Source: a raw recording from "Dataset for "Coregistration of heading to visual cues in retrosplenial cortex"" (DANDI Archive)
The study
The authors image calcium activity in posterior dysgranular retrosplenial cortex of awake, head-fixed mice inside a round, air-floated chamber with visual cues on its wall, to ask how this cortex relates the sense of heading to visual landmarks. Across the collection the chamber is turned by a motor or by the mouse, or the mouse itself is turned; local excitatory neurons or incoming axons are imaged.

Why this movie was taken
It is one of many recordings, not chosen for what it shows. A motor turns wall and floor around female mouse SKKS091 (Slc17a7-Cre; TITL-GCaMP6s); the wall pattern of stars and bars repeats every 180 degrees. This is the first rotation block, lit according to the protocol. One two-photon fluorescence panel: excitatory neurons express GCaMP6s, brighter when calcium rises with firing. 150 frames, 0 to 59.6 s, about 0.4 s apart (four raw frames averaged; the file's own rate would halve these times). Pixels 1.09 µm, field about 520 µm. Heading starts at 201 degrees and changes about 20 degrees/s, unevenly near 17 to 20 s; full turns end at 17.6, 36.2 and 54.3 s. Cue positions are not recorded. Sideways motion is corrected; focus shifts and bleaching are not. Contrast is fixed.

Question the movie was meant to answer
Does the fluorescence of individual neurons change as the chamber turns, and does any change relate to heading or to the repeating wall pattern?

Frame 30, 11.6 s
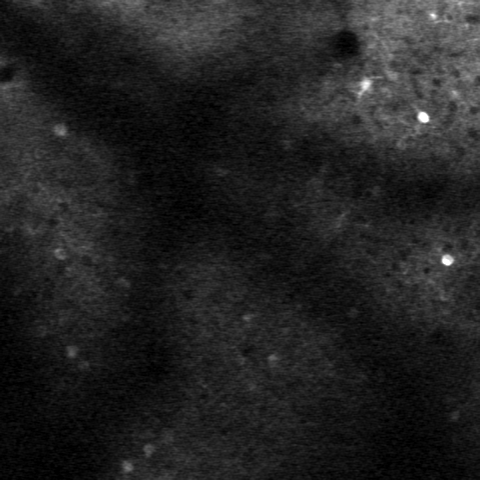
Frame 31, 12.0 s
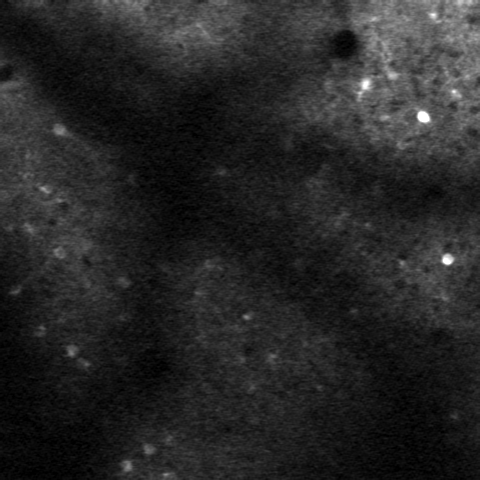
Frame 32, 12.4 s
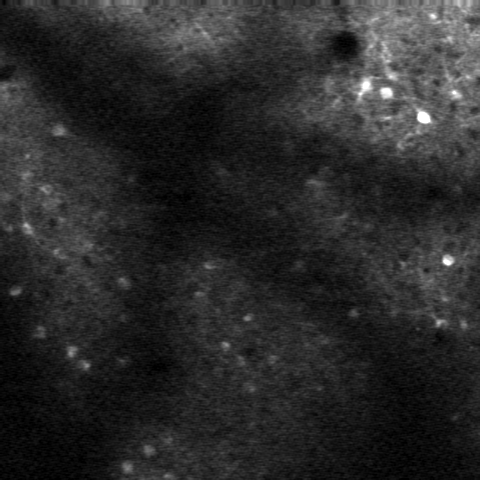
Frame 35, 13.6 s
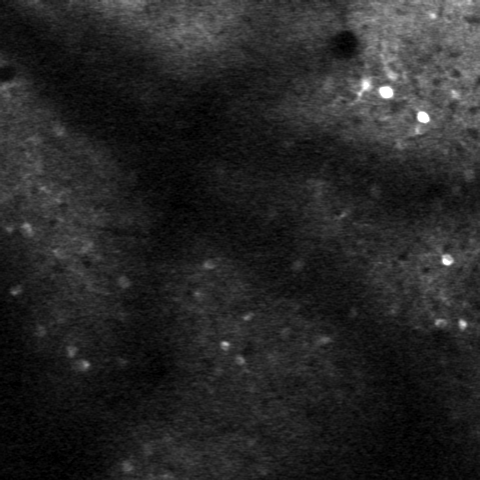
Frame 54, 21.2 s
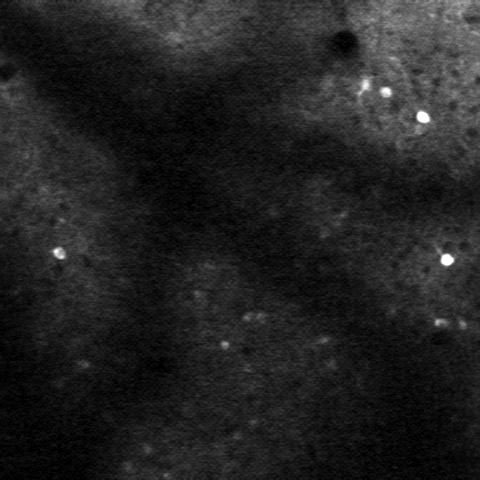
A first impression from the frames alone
A neuron fires steeply once per turn from the second turn on, but not in the first. Seen: the soma reaches the display limit in steep steps near 24.4, 42.0 and 59.6 s, two intervals of about 17.6 s. The plateaus after the first two are similar, about 3.6 s each. At the matching heading in the first turn (about 6 s) it brightened only modestly, and its 12.4 s burst came two-thirds of the way through that turn. Inference: heading or landmark tuning may settle only after one full exposure to the rotating cues, or the cell may have its own slow rhythm close to the turn period. The equal intervals, with rise heading drifting from about 326 to 308 degrees, leave the rhythm possible. The high signals at 0.0, 12.4, 50.4 and 53.6 s count against a clean preference.

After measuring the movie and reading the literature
One cell's late-settling heading response not shown
One brain cell in a mouse brightened near the same heading on each of four passes of its turning chamber, weakly on the first, but 7 of its 11 rises came at other headings, so one minute of film does not show that its response settled after one turn.

Tests the claim needs that could not be run: unclipped traces, later rotation blocks, other speeds and directions, no-rotation periods, and proof that the clip starts at the first turn. The test that could be run for this cell, turn-to-turn reliability, came out against it (P = 0.48).

The movie shows excitatory neurons in mouse retrosplenial cortex while a motor turns the chamber. The first reader saw one soma fire steeply once per turn from the second turn on, but not in the first, and suggested tuning settles after one exposure.

The steps are real. The cell jumps to or near the display limit at 24.4, 42.0 and 59.6 s, at headings 326, 317 and 308. The last is one final frame and the first starts from an already high level. Background tissue changes little across them, though slow drift is not excluded.

The contrast with the first turn is weaker than stated. At 5.6 to 6.4 s, heading 311 to 327, the cell also rose. So 4 of 4 passes show a rise at heading 308-334, the first a modest one, but 7 of 11 rises lie elsewhere. The four-pass coincidence reaches P = 0.004 to 0.06 against uniform times, but 0.08 to 0.55 against shifted times, with windows chosen afterwards; a 20-degree window did not find it.

The same cell was imaged in rec_16005669. There it is nearly saturated for about the first 24 s, then rises near 41.2 and 59.2 s at headings 270 and 273. The 18 s spacing recurs; the weak first turn does not. Population tuning agrees better between turns 2-3 than with turn 1 in the main movie, which favours settling, but not in rec_16005669.

In both recordings of this field the population resembles itself most, locally, at 18.0 s, though weakly, and tuning matches between recordings at 0 and 180 degrees. This fits the heading and landmark cells of the source paper (PMC10082791). No stationary control was run for that measure.

Of this neuron's 11 activity peaks, 6 fall on field-wide brightness surges and 5 do not; movement or arousal is an inference.

My reading, about 55%: a very active cell with slow, clipped bursts of mixed cause, perhaps weakly heading-related. At one speed, heading and an internal rhythm cannot be separated. Averaging would not make the steps, but clipping shapes the plateaus, and the excerpt may not hold the true first turn. Nothing here is established as new.

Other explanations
1. Heading or landmark tuning present from the first turn, masked by saturation and other bursts: about 28%. For: rises at heading 308-334 on 4 of 4 passes; by uniform redraw P = 0.004 to 0.063. In rec_16005669 whole-clip locking is P < 0.01. Against: by circular shift P = 0.08 to 0.55, windows were chosen after seeing the data, and a 20-degree window caught only 2 of 3 later turns (P about 0.77 to 1). Locking in rec_16005669 falls to P = 0.30 from turn 2, its reliability is P = 0.10, and this cell's tuning between recordings disagrees at offset 0 (-0.21; 0.34 at 180).
2. Tuning that settles after one turn: about 5%. For: the first matched rise is small; this cell's turns 2-3 agree (0.24 to 0.31) while 1-2 do not (-0.6); population tuning in main agrees more for turns 2-3 (0.159) than 1-2 (0.063) or 1-3 (0.070). Against: a rise is present in turn 1; using turns 2-4 alone gives weaker coincidence (uniform P = 0.041 to 0.156, shift P = 0.16 to 0.64) than using all four; population order is not repeated in rec_16005669 (0.058 for 2-3, 0.081 for 1-2, 0.098 for 1-3). Whether this was first exposure is unknown.
3. Intrinsic slow rhythm near the turn period: about 9%. For: equal intervals, and about 18 s again in rec_16005669 (autocorrelation 0.23). Against: in main it is 0.03 at 18 s and 0.47 at 27.6 s. Not separable from heading at one speed. A loose equal-interval test is passed at 17.6 s by 30% of ROIs in main and 24% in the stationary movie, so such intervals are common.
4. Focus shift or display artefact alone: about 3%. Against: background changes little across steps. For: slow drift is not excluded (see tried_and_rejected); clipping hides amplitudes.

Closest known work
Nearest: PMC10082791 (opened, read in part): same dataset, neurons tuned to heading or to repeated cues under rotation. Left over is only a possible change from the first to later turns, which the passages read do not address and which this movie does not establish.
PMC7064342 (opened, passages): retrosplenial landmark code more robust after task acquisition; trained sessions with reward, not one turn.
PMC10060160 (opened, passages): thalamic head-direction anchoring to shifted cues depends on duration of experience; different region and manipulation.
PMC7438634 (opened, passages): retrosplenial neurons carry locomotion and visual signals, with long-term stability; supports the movement rival, no rotation.
PMC10932540 (opened, passages): retrosplenial and thalamic head-direction cells shift together with a cue; not a first-exposure test.
PMC10781645 (opened, passages): minute-scale oscillatory sequences in entorhinal cortex; relevant to the rhythm rival, another region and longer periods.
PMC9761682 (not opened; search text only): environment symmetry gives multidirectional tuning in rat retrosplenial cortex; freely moving rats.

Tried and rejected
Focus as the cause. Measurements pointing to it: background component against brightness r = 0.85, and its frame-to-frame change against inferred activity r = 0.45, P < 0.01; -0.77 near the cell. Beyond 35 px from the cell the first component falls to -0.14 (P = 0.44), so that part was the cell's halo; but a second component stays at -0.50 (P < 0.01), a distant patch gives 0.61 (P < 0.01, visibly another cell's halo), and the left island's third component -0.29 (P = 0.03). In rec_16005669 components correlate -0.44 and 0.52 with brightness. Slow drift is thus not excluded. An unnotched version was dominated by a static moire.

Heading window: 20 degrees missed the 308-334 cluster; widening to 28-40 is post hoc.

Population test: ROIs at P < 0.05 were 14% in main, 12% in rec_16005669, 10.5% and 11% in two other rotating movies, 4.9% in the stationary movie with a made-up 18 s turn. A uniform turn instead of recorded heading gave 17% in main, so the uneven heading at 17-20 s may be a sensor fault.

Source of the pixels: averaging four raw frames limits timing to 0.4 s but would not create the steps. Fixed contrast makes flat plateaus. The excerpt (raw frames 237-836 of 7550) may not start at the first turn and stops at the third step. Rigid correction leaves focus shifts. Traces use 8-bit clipped frames with approximate gamma inversion. Times halve if the file's rate is right.

One run returned no output and was redone. rec_16005677 was opened but not matched.

